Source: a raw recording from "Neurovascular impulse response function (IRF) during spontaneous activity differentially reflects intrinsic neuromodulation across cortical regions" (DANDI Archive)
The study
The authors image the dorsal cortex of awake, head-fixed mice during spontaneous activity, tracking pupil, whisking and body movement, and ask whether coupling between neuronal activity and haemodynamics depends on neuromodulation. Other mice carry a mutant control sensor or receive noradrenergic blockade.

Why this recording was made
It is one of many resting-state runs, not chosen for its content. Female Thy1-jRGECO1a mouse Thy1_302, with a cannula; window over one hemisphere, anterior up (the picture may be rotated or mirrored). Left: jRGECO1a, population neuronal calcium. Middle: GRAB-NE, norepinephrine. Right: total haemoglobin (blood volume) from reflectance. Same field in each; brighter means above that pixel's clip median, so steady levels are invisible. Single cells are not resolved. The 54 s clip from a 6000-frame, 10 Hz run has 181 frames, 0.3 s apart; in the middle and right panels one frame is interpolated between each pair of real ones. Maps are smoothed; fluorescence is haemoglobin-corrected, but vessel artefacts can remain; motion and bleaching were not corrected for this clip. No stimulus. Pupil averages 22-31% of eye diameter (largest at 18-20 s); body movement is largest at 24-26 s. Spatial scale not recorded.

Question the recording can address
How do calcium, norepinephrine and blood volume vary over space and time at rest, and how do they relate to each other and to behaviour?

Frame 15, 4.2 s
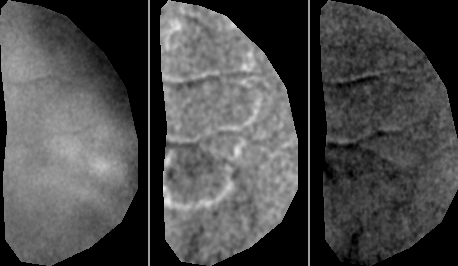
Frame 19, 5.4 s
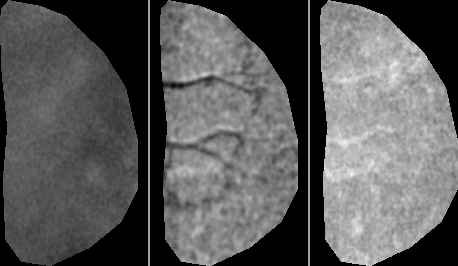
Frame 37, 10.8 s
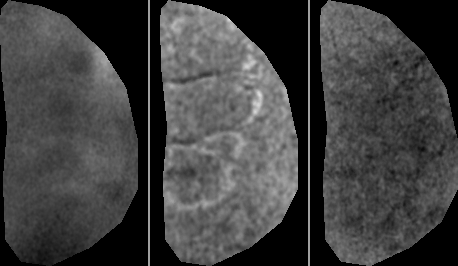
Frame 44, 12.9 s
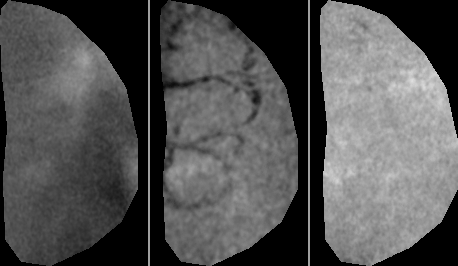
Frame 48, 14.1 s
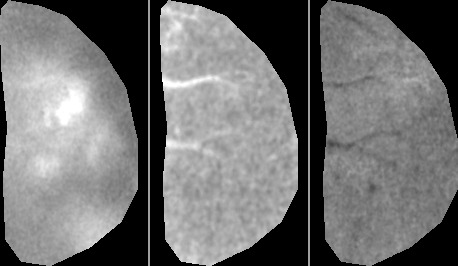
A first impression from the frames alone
Tissue inside one pial ring changes GRAB-NE in the opposite direction to the ring. Seen: the enclosed tissue is dark while the ring is bright at 4.2, 10.8, 18.6, 20.7, 27.6 and 52.2 s. It is bright while the ring is dark at 22.8-23.1 s and weakly at 12.9 s. The larger anterior loop shows this less. Blood volume near the midline there also swings strongly, so haemoglobin may be overcorrected in this tissue and undercorrected over the artery. A real local difference in norepinephrine is less likely but has not been tested. Either way, a whole-hemisphere GRAB average mixes opposite signs.

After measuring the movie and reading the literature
Norepinephrine ring pattern is a blood-correction error
In one clip of one mouse, the 'norepinephrine' signal inside a ring-shaped patch of cortex moves opposite to the ring once the shared signal is removed, but both follow blood volume at the same moment with opposite signs, and a mouse with a sensor designed not to sense norepinephrine shows the same kind of opposite-sign patches, so the contrast is most likely left over from the blood correction.

Does one patch of posteromedial cortex handle norepinephrine differently from its rim? Probably not. The direct test, going back to uncorrected green light with both reflectance channels, could not be run.

The pattern is real in the pixels of this one clip but was overstated. Ring and enclosed tissue mostly rise and fall together (raw r +0.57 to +0.82), with opposite raw signs in 28 of 91 samples. Once the hemisphere-wide signal is removed they oppose in 71 of 91 samples (r -0.75). Of 11 real samples at or beside the reader's times, 8 oppose in raw sign and 11 after removal.

What remains follows blood. The interior residual nearly copies local total haemoglobin (r +0.94), with no help from calcium; the ring follows it inversely (r -0.79). Both peak at zero lag, and removing each region's own haemoglobin abolishes the opposition (-0.75 to +0.12). Noradrenergic constriction would predict a negative relation in tissue; it is positive.

The enclosure is not special. Tissue behind the ring opposes the arc as often as the posterior interior does (61 of 91 each), with similar slope (0.23 and 0.21 %/uM). The slope strengthens away from the arc, so this is not a halo.

The lower arc is probably not a pial artery: haemoglobin on it matches its flanks. In the one other GRAB recording of this mouse, aligned by vessels, it is absent and shifts of up to 20 px do not recover it. What it is remains untested.

The control points the same way, in one mouse. With a mutant sensor, patches chosen in the first half keep slopes of +0.40 and -0.45 %/uM in the second and oppose each other (r -0.81). The same held-out test is positive in 5 of 5 green-sensor movies from 4 mice.

Against this reading: about half of the arc's held-out variance is unexplained, its gain on the shared signal is higher, residuals correlate weakly with movement (|r| 0.34), displacement was not measured, and a similar-looking ring in another mouse did not show ring-interior opposition (r +0.09, small mask). The shared fluctuation is as large with the mutant sensor, so it too should not be read as norepinephrine.

Best explanation: a correction with assumed pathlengths that overshoots in some tissue and undershoots along the ring. This cause is inferred from sign. Uneven blood contamination of GRAB-NE is known, and limits of average pathlengths are discussed in print. The first reader's preferred reading holds; 'pial' and 'tissue inside one ring' do not. The warning that a hemisphere average mixes signs stands for this clip (mean r -0.20, range -0.61 to +0.49).

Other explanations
Probabilities are for each rival as the main cause, except 3, which concerns only what the ring is and is compatible with the best explanation.

1. Filter or smoothing halo (0.02). Against: outside, slope goes from -0.17 on the arc to +0.23 at 4-8 px and stays 0.22-0.28 to 44 px; inside it rises away from the arc from 0.16 to 0.43 at 24-28 px. The first reader's refutation test is half met: posterior interior and posterior exterior agree with each other, but the anterior interior is stronger.

2. Real local norepinephrine difference (0.04). Against: zero lag, positive sign in tissue (noradrenergic constriction predicts negative), loss of the opposition after removing HbT, same range in the one mutant mouse. Not excluded: sub-second leads, and a small real part inside the unexplained variance. The mutant animal is one mouse of another strain with a different window.

3. The lower arc is a vessel (0.15). The vessels from the midline at y about 80 and 145 are real. Against for the arc: no HbT ridge; absent in rec_16137820 after vessel registration (r 0.72), where its slope is +0.31 instead of -0.22, and shifting by up to 20 px finds contrast of at most -0.10 against -0.56. For: a vessel with steady volume cannot be excluded without a baseline image. Alternatives (window membrane, fluid edge, regrowth, expression edge) are untested guesses.

4. Motion (0.04). Displacement was not measured. Bipolar vessel edges in some frames look like motion, and residuals correlate weakly with movement. Against: in 44 of 91 samples from low-movement bins r is 0.95, -0.77 and interior-arc -0.68.

5. Calcium crosstalk (0.01): calcium explains 2% of the interior residual.

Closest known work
PMC12119086 (opened, passages), the nearest: GFP and GRAB fluorescence in mouse cortex, including widefield GRAB-NE1m, is strongly shaped by haemodynamic occlusion, unevenly over cortical regions and depths. Same: blood-driven, spatially uneven GRAB signals. Differs: the passages read do not show neighbouring patches of opposite sign left after a two-wavelength correction, or a ring.

PMC5003860 (opened): the two-wavelength Ex-Em correction, with estimated pathlengths, a section on limits of one average pathlength, and minor vessel artefacts after correction. Same: the proposed mechanism. Differs: GCaMP; no map of over- and undercorrection in the passages read.

PMC11177117 (opened, passages): instrument and correction for GRAB-ACh. Same design; no residual map in the passages read.

PMC10238096 (abstract only): noradrenergic axon activity coordinated across dorsal cortex; another method.

Left as new: only the description of stable, sharply edged, opposite-sign residual patches in these five corrected clips.

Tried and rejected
Artery for the lower arc, halo and calcium crosstalk: see rivals. The first arc ROI held a fragment of the lateral crescent; repeated with a clean arc. Segmenting a similar ring in rec_16137772: ring -0.31, outside +0.13 %/uM, but the inside mask had 29 px and ring-inside r was +0.09, so ring-versus-interior did not repeat there. In rec_16137820 the positive patches are weak in raw traces (r 0.17; residual 0.88), and the lateral crescent, loop and large-ring slopes are smaller than in the main movie (big ring -0.01 vs -0.41, though part of that is imperfect registration, since a shifted large ring is visible). Slope maps of the two recordings agree only moderately (r 0.54).

COULD PROCESSING HAVE PRODUCED IT? Median subtraction per pixel removes only steady levels and cannot create anticorrelation over time. Subtracting the hemisphere median forces some positive and some negative residuals; raw correlations also differ in sign, so it is not the whole cause. Smoothing of 0.8-1.5 px is much smaller than the patches. Interpolation was removed. Clipping touches 3 samples. The clip is 54 s of a 600 s run, so stability beyond it is untested. The authors' own correction is the step that most probably produced it.

